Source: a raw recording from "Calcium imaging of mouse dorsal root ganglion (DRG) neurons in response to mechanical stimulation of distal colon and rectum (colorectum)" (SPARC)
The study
The authors harvest mouse colorectum with its spinal nerves and dorsal root ganglia (DRGs, T12 to S1), keep them in 32–34°C Krebs solution, and image ganglion neurons while applying mechanical (distension, mucosal shear) and then chemical stimuli to the attached colorectum.

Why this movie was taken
It is one of many recordings collected to characterize how colorectal afferents respond and where they sit in the DRGs. Here: L1 DRG, female, 15.5 weeks, saline group; the stimulus, read from the file name, is fluid flow along the colorectal lining (20–30 ml/min in the record). VGLUT2 sensory neurons express GCaMP6f (brighter when calcium rises); only a small share serve the colon. Widefield. Top: fluorescence as deposited, reduced in size. Bottom: same field, aligned, each spot's rise over its baseline relative to its surroundings (black none, white 4%), lightly smoothed; it hides field-wide changes, and movement, focus shifts, debris or dust can light it up. 175 frames, listed as 0 to 34.8 s (about 0.2 s apart), one in 12 of 2100 kept, so brief events can be missed. The record's frame rate and pixel size do not fit this file, so timing is uncertain and scale unknown. Stimulus onset is not recorded.

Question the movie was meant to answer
Do any neurons in this ganglion change their calcium signal during mucosal shear, and if so which, where and when?

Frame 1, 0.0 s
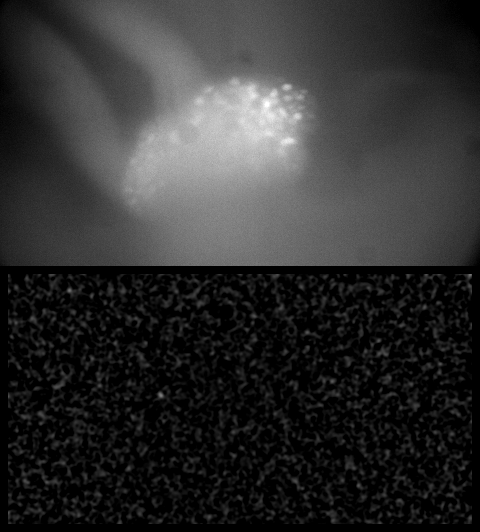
The L1 dorsal root ganglion holds the cell bodies of sensory neurons whose peripheral axons run to skin, muscle and viscera and whose central axons enter the spinal cord. Only a small share serve the colorectum, probably through the lumbar splanchnic nerve. When flow shears the mucosa, mechanically gated channels in sensitive endings should depolarize them. Spikes then travel to the ganglion, and if they invade the soma, voltage-gated calcium channels open and GCaMP6f brightens. In other neurons this indicator rises quickly and decays over hundreds of milliseconds or longer, so spike trains sum into a larger signal. The experiment asks which somata, if any, carry that message.

At this moment the ganglion looks largely quiet. VGLUT2 neurons stand out as round somata, crispest at the end away from the two pale bands, which are probably nerve or root trunks. Their steady brightness reflects indicator level, resting calcium and focus, so a bright cell is not necessarily an active one. In the relative-change map those bright somata do not stand out. One faint compact spot falls within the ganglion near its margin where the trunks join; it could be a neuron slightly above baseline, perhaps spontaneously active, but one frame cannot separate that from noise or movement.

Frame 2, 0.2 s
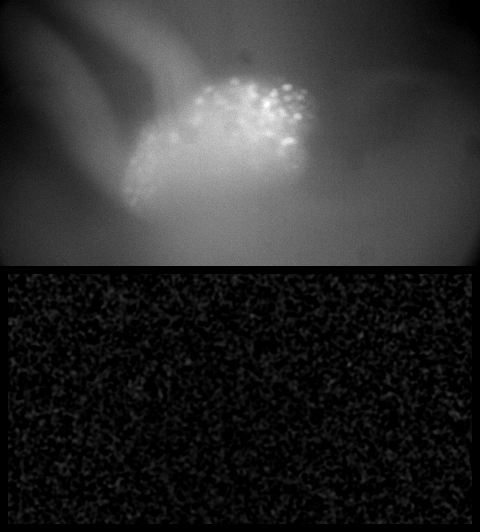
No neuron shows a sustained calcium rise over this interval, so the ganglion still looks largely at rest. The bright VGLUT2 somata at the end away from the trunks keep their places and roughly their brightness, and none rises above its own baseline. No shear-driven volley is evident here, although without a recorded onset I can't tell whether flow has started.

The faint spot near the trunk junction, which I raised as a possible active neuron, has sunk close to the background within one interval. At 0 s it stood above any flicker outside the ganglion in that frame, so noise alone is not a comfortable explanation. Yet in other DRG somata GCaMP6f takes about 1–2 s to return to baseline after firing [PMC6513768], so a loss within 0.2 s is too quick for calcium clearance, if the timing is right. The first frame is also noisier across the whole map. Slight movement, a chance fleck or the tail of a small transient all remain possible, and only a return at the same site would favour a neuron.

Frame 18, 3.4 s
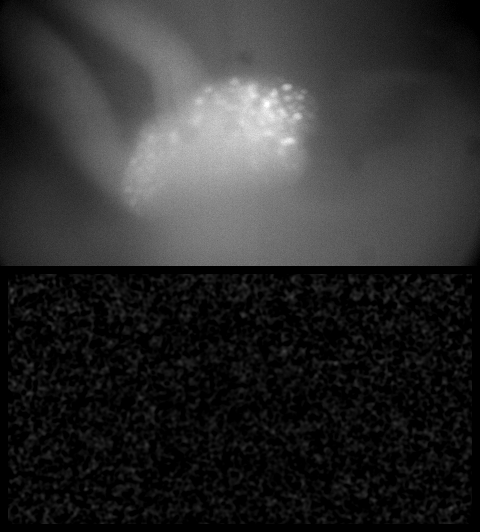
Two somata near the trunk-side margin probably fire briefly in these three seconds, so the ganglion is not fully at rest. The first lies at the site of the spot I raised at 0 s: its calcium climbs from about 1.0 s, peaks a little over 1% above baseline near 1.4 s and is gone by about 2.2 s. The return of a signal to that exact place favours a real neuron. The second, a few soma-widths along the margin toward the trunk-end tip, rises more weakly from about 2.2 s and fades by 3.0 s. It is close to the flicker, so I hold it with less confidence.

Each rise lasts roughly a second, as expected when one or a few spikes reach a soma and pumps and buffers then clear the calcium. The bright far-end somata keep their positions and brightness, and no neuron holds a sustained rise.

The ganglion itself stays still throughout, with no sign that anything is yet pulling on its nerve. If flow has not begun, these small transients are ongoing discharge and set the background against which any shear response must be judged.

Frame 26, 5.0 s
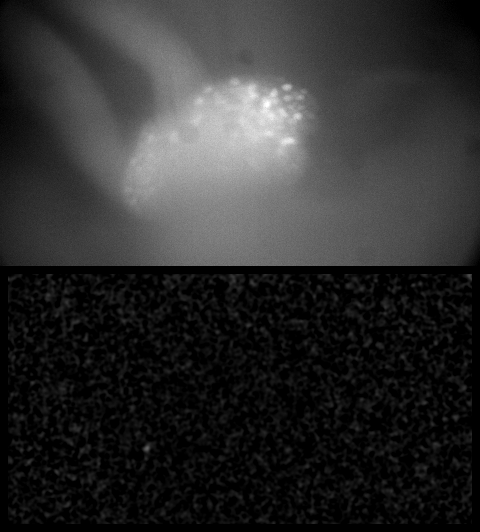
One neuron in the trunk end of the ganglion is probably firing: a single compact, soma-sized spot appears there by about 3.8 s and is still in the same place at 5.0 s, a little over 1% above its baseline. It persists across successive samples and stands clear of the flicker outside the ganglion. A slow climb held this long suggests repeated spikes reaching the soma, each adding calcium before the last is cleared, rather than one isolated spike, if the timing is right.

The bright somata at the far end stay at baseline, so this is not a ganglion-wide volley, and a general shift in focus is less likely. The tissue has not moved from its starting position, which also argues against local movement, though debris remains possible. One lone responder would fit the small share of colonic afferents here. The still tissue, however, gives no hint that flow has begun, so ongoing discharge is at least as likely as a shear response. The cell lies several soma-widths from the margin soma that showed the 0 s spot and fired at about 1.4 s, so it is a different neuron.

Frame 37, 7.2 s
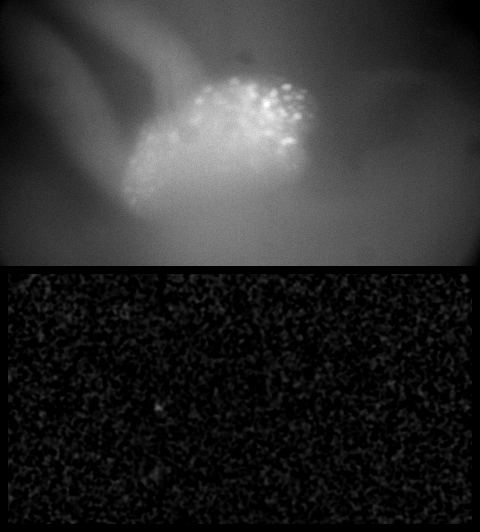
Flow along the mucosa probably starts at about 5.2 s, because the ganglion then shifts by a few hundredths of a soma-width while dust on the optics stays put. A similar shift starts near 5 s in another flow recording of this ganglion, and during distension it comes in four steps, so it likely reflects the stimulated gut tugging on the nerve.

The first candidate neuron, already raised before this shift, does not build further: its spot at the trunk end weakens, stays in place until about 6.0 s and is lost in the flicker by 6.6 s. A rise that precedes the probable onset is more likely ongoing discharge than a shear response.

A second soma, near the dim cells along the trunk-side margin and well separated from the first, climbs out of the flicker from about 6.8 s and is as strong as the first by 7.2 s. It was quiet until after the ganglion moved. A delay of more than a second would allow flow to develop and spikes to accumulate calcium, but one climb after the shift does not prove the link. The bright far-end somata remain at baseline.

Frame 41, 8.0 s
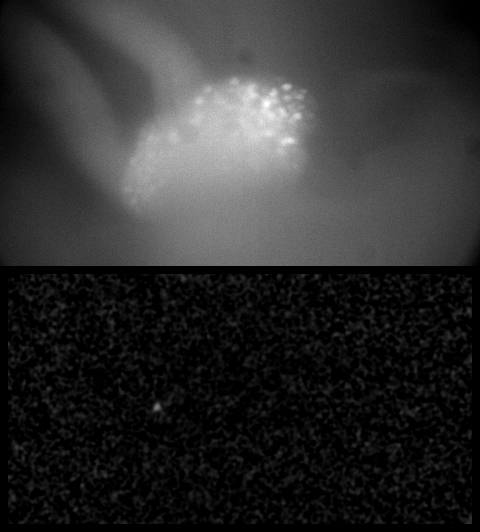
The second candidate neuron now looks like a real calcium transient: its spot at the trunk-side margin stays in place in every sample from 7.2 to 8.0 s, brightens over the first few tenths of a second, and peaks near 7.8 s. A climb lasting most of a second suggests that a train of spikes is reaching this soma and adding calcium faster than it is cleared. A single spike would probably be fading by now, if the timing is right. Small local movement remains possible, but the neighbouring dim somata show no matching change.

No other neuron joins it. The bright far-end VGLUT2 somata stay at baseline, and a faint, diffuse patch near the ganglion's trunk-end tip is lost in the flicker by 7.6 s, so I don't count it. One cell active at a time fits the few colonic afferents expected here. This cell, silent until the ganglion shifted and then firing within about two seconds, is the first whose timing fits a mucosal response, though chance discharge could coincide. Colonic mucosal afferents are generally silent at rest and answer light mucosal contact with a brief burst [PMC6288476], which this resembles so far.

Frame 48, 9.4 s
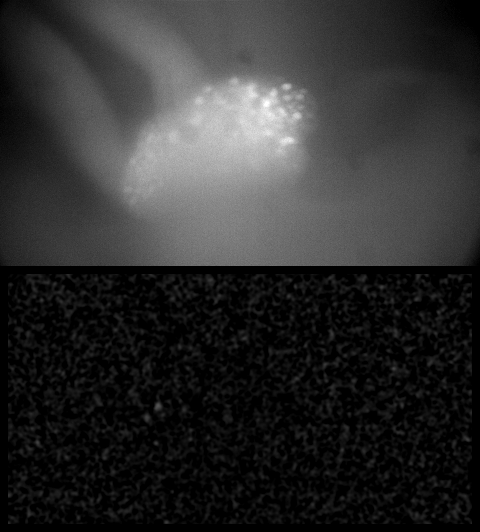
The second candidate neuron probably fires in bouts: its calcium falls from 8.0 s until it barely clears the flicker at 8.8 s, then climbs again at the same site by 9.0 to 9.2 s and is still raised at 9.4 s. The fall suggests that spikes paused or slowed long enough for pumps and buffers to clear calcium, and the rebound that a fresh burst reached the soma.

A fainter spot emerges beside it, on the side toward the trunk-end tip, hinted at by 9.2 s and clearer at 9.4 s. It sits where a weak rise appeared at 2.2 to 2.8 s, which favours a neighbouring neuron firing lightly, and one that was already active before the ganglion shifted. A slight local movement among these dim somata could still contribute.

The bright far-end somata stay at baseline, so any activity remains local. The ganglion remains displaced, so flow is probably continuing; the second candidate's bouts could follow fluctuating shear, whereas its neighbour's earlier activity points to discharge that does not need flow.

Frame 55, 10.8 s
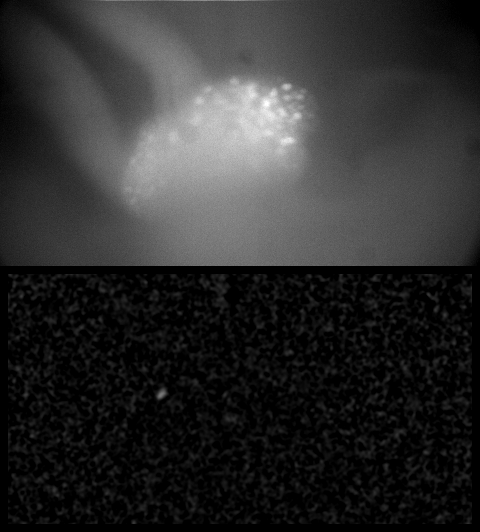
A neuron at the trunk-side margin is probably firing, but it is not the second candidate resuming its bouts. That cell's calcium fell from 9.4 s and was lost in the flicker by about 10.0 s. The new signal appears by 10.2 s, one to two soma-widths along the margin toward the trunk junction, and climbs to 10.8 s. It occupies the site that brightened at about 1.4 s, so this is probably the same neuron firing harder. A rise over several samples fits spikes arriving faster than the soma clears calcium. The faint neighbour I raised at 9.4 s fades over about a second at its own site, as a small transient should.

A weaker compact spot deeper in the ganglion body builds from about 9.6 s, is present at 10.4 and 10.6 s and is weaker by 10.8 s, perhaps a brief transient in a blurred cell. The far-end somata stay at baseline.

Staggered activity in neighbouring neurons fits these separate sites better than one shared movement. Flow is probably on, but the margin cell also fired before the ganglion shifted, so shear may at most have strengthened it.

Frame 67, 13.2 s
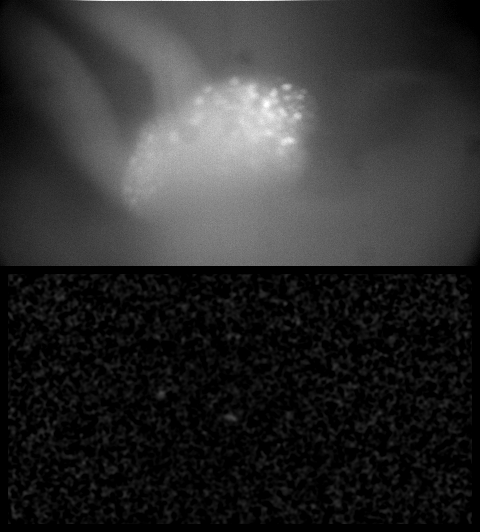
The neuron on the trunk-side margin has completed the strongest calcium transient so far. Its signal climbs from 10.8 s to a peak near the top of the map's scale at 11.6 s, then falls steadily until it barely clears the flicker at 13.2 s. A rise over about a second suggests a spike train adding calcium faster than the soma clears it. The smooth decline fits a train that stopped or slowed, leaving pumps and buffers to restore baseline. The spot stays fixed as it rises and falls, which argues against drifting debris, though not against a brief local focus shift.

I called the deeper spot a brief transient too early: it persists or returns at the same site, builds to about 12.4 s and remains raised at 13.2 s as the margin cell fades. It is probably a second, blurred neuron firing on its own time course. The far-end somata stay at baseline, so activity remains sparse; shear and spontaneous discharge both remain possible.

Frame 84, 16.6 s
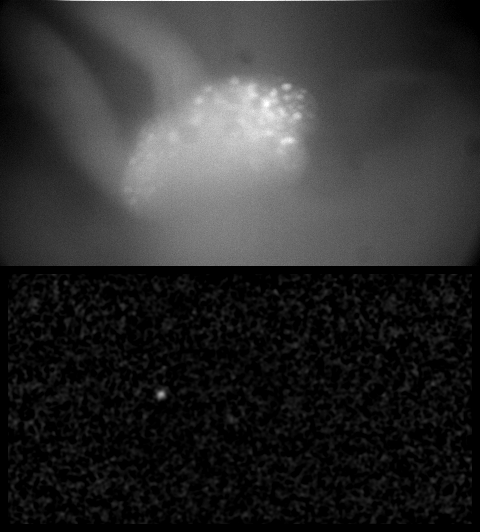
The strongest margin neuron is probably firing a second strong bout. Its calcium had nearly finished falling by about 13.8 s and stayed low for almost two seconds. It then rose again at the same site from 15.8 s and is brighter still at 16.6 s. A gap followed by a renewed climb suggests that spikes stopped, pumps and buffers restored baseline, and a new train then reached the soma. Return to one fixed site makes drifting debris unlikely, though not a recurring local shift.

The neighbour a few soma-widths toward the trunk-end tip rises by 14.8 s, is clearest near 15.6 s and is only a trace by 16.6 s. It is at the site that was weakly active at 2.2 s and 9.4 s, so one neuron is probably bursting repeatedly, both before and after the ganglion shifted. The deeper, blurred neuron dips at 13.8 s, rebounds to 14.8 s, then fades.

These offset time courses argue against one shared movement and fit independent bouts in a few cells. The far-end somata stay at baseline. The neighbour's bursts look spontaneous; for the margin cell, intermittent shear drive and intrinsic bursting both remain possible.

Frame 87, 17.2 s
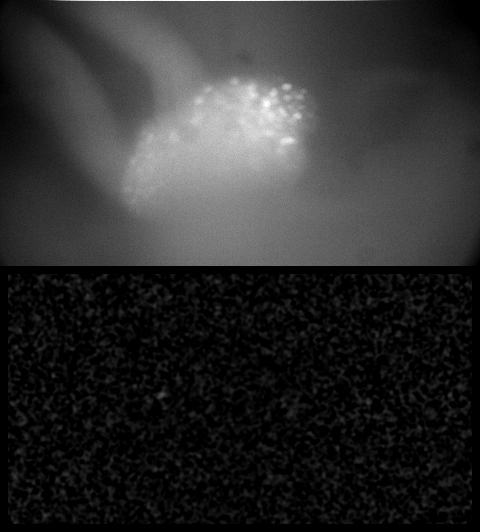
The strongest margin neuron's second strong bout is ending: its calcium signal falls in each sample after 16.6 s and is down by about half at 17.2 s. The climb I described at 16.6 s was therefore close to its peak. This bout is smaller than the first, reaching a little over half its height, so fewer or more widely spaced spikes probably reached the soma. The fall is about as quick as after the first bout, halving in roughly 0.7 s each time. Similar decay from different peaks fits the same pumps, buffers and indicator unloading once spikes stop, rather than a different mode of firing.

The dim somata toward the trunk-end tip change too little in sharpness to explain the fall. The deeper neuron's trace sinks into the flicker, and a faint diffuse patch among the far-end somata is too close to flicker to count as firing. The ganglion remains displaced, so flow is probably still on as this cell falls silent. Its bouts therefore do not track the presence of flow, although a brief change in shear or intrinsic bursting could have set their timing.

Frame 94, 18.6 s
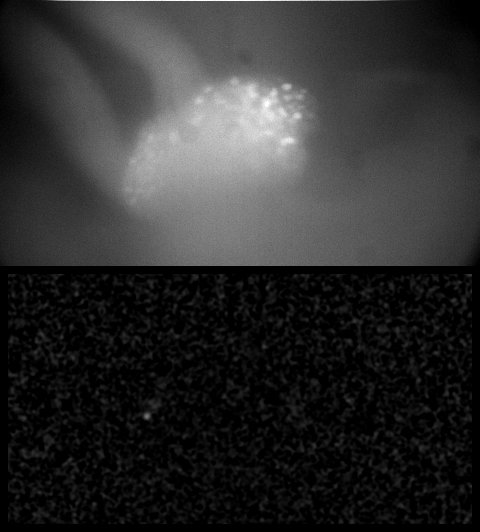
The strongest margin neuron has finished its second strong bout: its calcium signal lingers weakly to about 17.8 s and is lost in the flicker by 18.2 s. That tail fits pumps and buffers clearing what remained. The ganglion then falls quiet briefly.

At 18.6 s a compact, soma-sized spot appears a few soma-widths toward the trunk-end tip, at roughly half the map's scale and only hinted at by 18.4 s. It lies at the site of the neighbour that was active near 15.6 s, so that neuron is probably starting another burst, though a single strong sample cannot establish how long it will fire. A faint, diffuse patch beside it, hinted at by 18.4 s, falls at the second candidate's site on the margin, silent since about 10 s. It may be that cell firing again, or light scattered from its brighter neighbour.

The far-end somata stay at baseline. Activity still comes and goes within one small group. The tip-ward neuron has burst both before and after the ganglion shifted, so its return does not implicate shear; renewed firing in the second candidate would be more telling.

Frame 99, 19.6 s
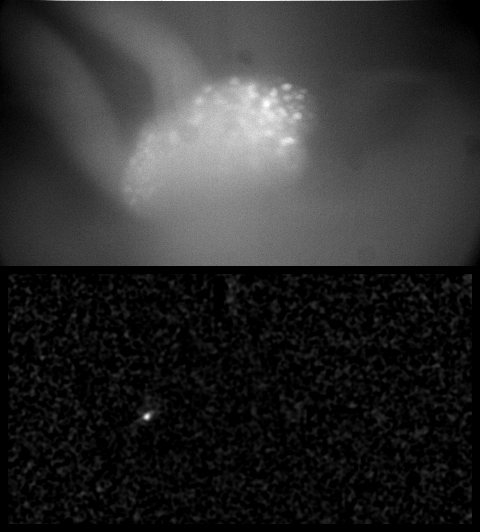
The neuron toward the trunk-end tip is probably firing a strong train. The spot I held back on at 18.6 s brightens at one fixed site to about 19.2 s, when it nears the top of the map's scale, rivalling the strongest margin cell. Calcium building over roughly 0.8 s fits successive spikes reaching the soma faster than pumps and buffers can clear it. The signal holds to 19.4 s and has begun to fall by 19.6 s, so spikes have probably slowed and clearance now exceeds entry.

The spot also stretches into a faint streak by 19.6 s. Calcium in a proximal axon is conceivable, but slight movement or blur is more likely, since a dark-and-bright pair appears outside the ganglion at the same time. The diffuse patch at the second candidate's site weakens while this neuron brightens, so it is not simply scattered light.

The far-end somata stay at baseline, so this is one cell's bout, not a volley. It is the largest of several bursts from a neuron already active before the ganglion shifted, which favours intrinsic bursting, though flow could have enhanced it.

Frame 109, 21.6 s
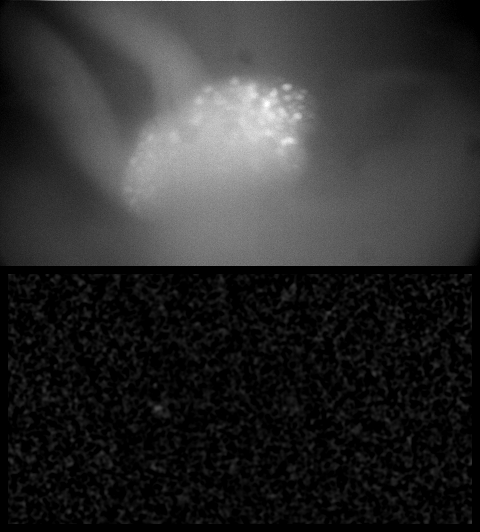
The strongly firing neuron toward the trunk-end tip has ended its bout. Its calcium falls from 19.6 s, is weak by 20.4 s and is almost lost in the flicker by 21.4 s. That fits a spike train stopping while pumps and buffers clear the soma; the slight softening of nearby somata by 21.6 s is too small to account for it.

The second candidate on the margin is now probably firing again. The patch at its site matches its neighbour by 20.2 s and outlasts it at 20.4 to 20.6 s, dips by 21.0 s, then climbs to a compact spot that is clearest at 21.4 s and still raised at 21.6 s. The dip and rebound repeat the pattern of bouts this cell showed between 7 and 10 s. Its separate site and timing make the axon I suggested for the streak at 19.6 s less likely.

The far-end somata show no convincing rise. Activity remains confined to this small group. The second candidate has so far fired only while the ganglion was displaced, which keeps it the best fit to a shear response, though about eight silent seconds under probable flow argue against steady drive.

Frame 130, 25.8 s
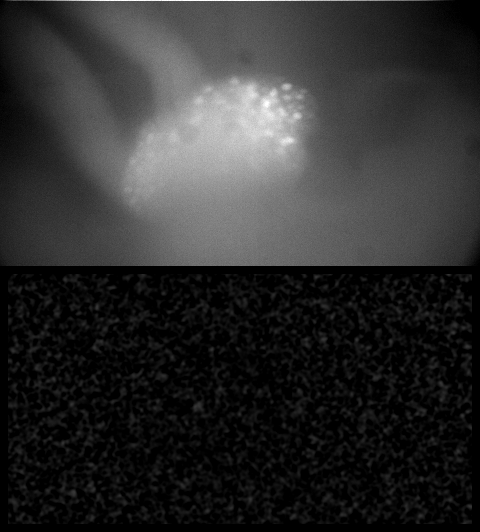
A neuron in the ganglion body, inward from the trunk-side margin, has probably begun firing. A trace appears by 22.4 s, strengthens by 23.6 s, is still raised at 24.4 s and is clearest at 25.2 s, near half the map's scale. By 25.8 s it has fallen by about half but not to baseline. A build-up over more than two seconds at one fixed site fits spikes reaching the soma slightly faster than it clears calcium; the quicker fall suggests they then slowed. It lies about four soma-widths from the deeper neuron that faded at 17.2 s, so it is a different cell.

The second candidate on the margin falls quiet by 22.2 s, then rises weakly at the same site at 25.0 to 25.2 s and is near the flicker by 25.8 s. That recurrence supports a real cell that fires in short bouts, still within the period when the ganglion is displaced.

The far-end somata stay at baseline. Overlap between two cells is not a common volley. The body neuron starts some seventeen seconds after the probable flow onset, so shear is not an obvious trigger for it.

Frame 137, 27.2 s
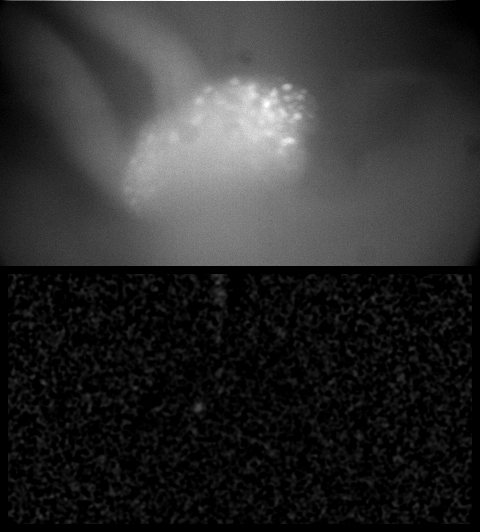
Flow along the mucosa probably stops by about 27.2 s, because the ganglion, displaced since about 5.2 s, slips back to its starting position at 26.6 to 27.2 s. The second candidate on the trunk-side margin fires once more just before this: its spot appears at 26.0 s, peaks by 26.2 s and sinks to near the flicker by 26.8 to 27.2 s, fitting a short burst. All its clear bouts so far fall while the ganglion was displaced.

The deeper neuron in the ganglion body is probably still firing. Its calcium rises a little at the same site by 26.2 s, eases to 26.8 s, then rebounds to a compact spot at 27.2 s. Fresh spikes reaching the soma before it clears calcium would produce this repeated, modest rise. A fainter, diffuse patch farther into the body rises with both cells near 26.0 s. Such overlap could reflect shared drive, but also one small movement; trunk-end somata are slightly softer by 27.2 s and a streak appears outside the ganglion.

The body cell's rebound as the tissue returns suggests that it does not need flow. The far-end somata stay at baseline.

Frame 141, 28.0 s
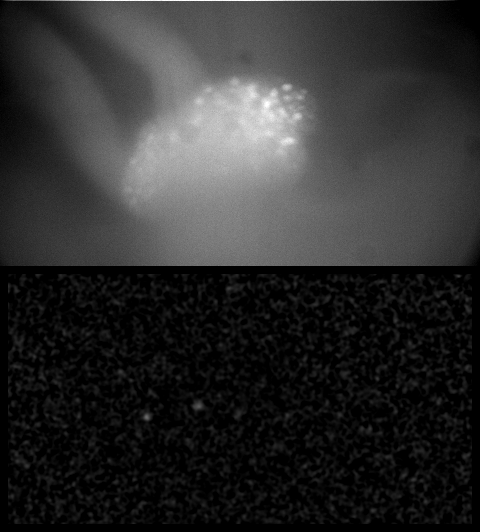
Two neurons in the trunk half of the ganglion are probably firing together just after flow seems to have stopped. The deeper body neuron never fully clears its calcium after 27.2 s: its signal softens at 27.4 to 27.6 s, then strengthens modestly at the same site by 27.8 s and holds to 28.0 s. Intermittent spikes arriving before clearance is complete would keep it raised like this. The other soma, nearer the trunk-end tip, is the repeat burster last active at 18.6 to 21 s. A hint at 27.6 s becomes a compact spot at 27.8 s and stays to 28.0 s, fitting a fresh burst. Because the ganglion is back at its resting position, neither signal is easily credited to shear.

A faint, diffuse patch farther into the body also rises, about three soma-widths from the one seen around 26.0 s. It lies within about a soma-width of the deep, blurred neuron that was active from about 10 to 17 s, but it barely exceeds flicker. The trunk-end somata look slightly sharper by 28.0 s, so refocusing could contribute a little to the joint rise. The far-end somata and the second candidate on the margin stay near baseline.

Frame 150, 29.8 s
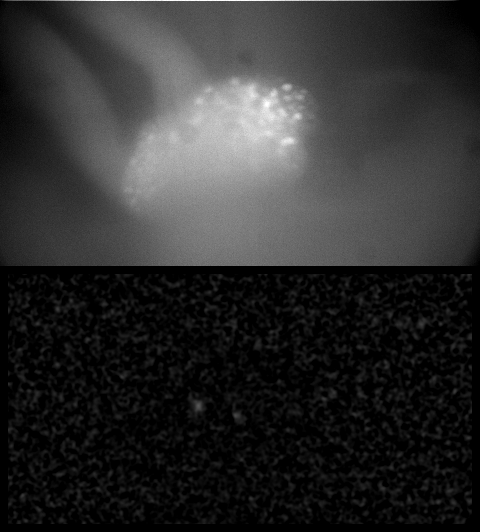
Two neurons deep in the ganglion body are probably firing in overlapping bouts, while the soma nearer the trunk-end tip has gone quiet. That cell's calcium weakens by 28.4 s and is lost in the flicker by 29.0 s, as expected once a short spike train stops. The deeper body neuron eases to a modest level at 28.8 s, then recovers at the same site by 29.2 s and strengthens to 29.8 s, suggesting more spikes before its calcium had cleared.

The patch farther into the body, which I called barely above flicker at 28.0 s, returns at one site after fading at 28.8 s, but reaches only the upper edge of the flicker by 29.8 s. A weakly active, blurred neuron there is plausible.

The two body cells dip and recover together, which could reflect common drive or chance. Movement is a weaker explanation than before, because the ganglion has kept its resting position since about 27.2 s and the tip cell does not return with them. With flow probably over, this activity looks like ongoing discharge. The second candidate on the margin remains silent, and the far-end somata show no convincing rise.

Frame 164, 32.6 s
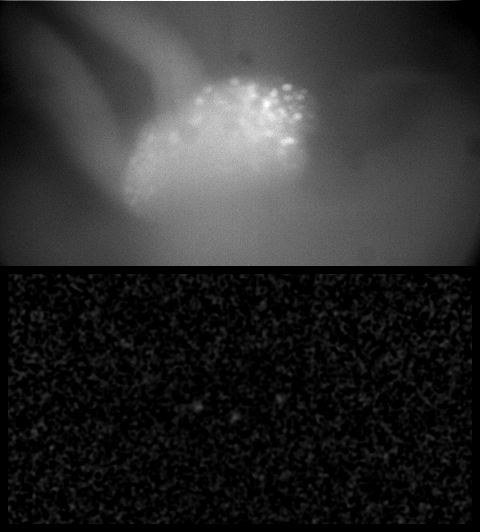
The deeper body neuron nearer the trunk-side margin is probably firing at a low, nearly continuous rate. Its calcium stays modestly raised from 29.8 to 32.6 s, with gentle swings, and has not returned to baseline since it rose at about 22.4 s. Intermittent spikes, with incomplete clearance between them, would hold it there. Because it remains raised more than five seconds after flow seems to have stopped, shear cannot be sustaining it directly.

Its partner farther into the body does more: it is faint at 30.2 s, rises by 31.0 s, is clearest at 31.6 to 31.8 s and eases by 32.2 s. Only the partner changes strongly here, so the two follow separate schedules, which weakens the common drive I raised at 29.8 s. The small differences between their levels are too close to flicker to show a true alternation, and out-of-focus blur makes them hard to size.

A third faint spot appears by 32.6 s beside the inner edge of the bright far-end somata, just clear of the flicker. It may be a neuron there starting to fire, but a rise this weak needs to persist. Activity stays sparse.

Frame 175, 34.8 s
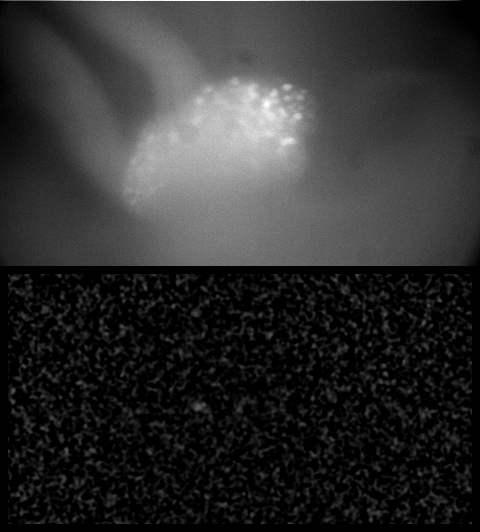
The deeper body neuron nearer the trunk-side margin is probably still firing at a low rate as the recording ends. Its calcium stays modestly raised at one site, dips near 33.8 s and recovers by 34.4 s, as expected if new spikes arrive before clearance is complete. The repeat burster nearer the trunk-end tip fires again, rising from 33.0 s, peaking near 33.4 s and fading by 34.0 s. The partner farther into the body weakens from 33.4 s and cannot be told from the flicker at 34.8 s, when noise rises across the whole map. The faint spot beside the far-end somata lasts to about 33.2 s, fades and returns at the same site at 34.2 to 34.4 s, so a weakly active neuron there is plausible.

Over the recording, a handful of probable neurons showed small calcium bouts, with no ganglion-wide volley. If the ganglion's displacement from about 5.2 to 27.2 s marks flow, most were active outside it too and look spontaneous. The second candidate on the trunk-side margin is the exception, firing only within that period, which makes it the likeliest shear responder but does not prove it.

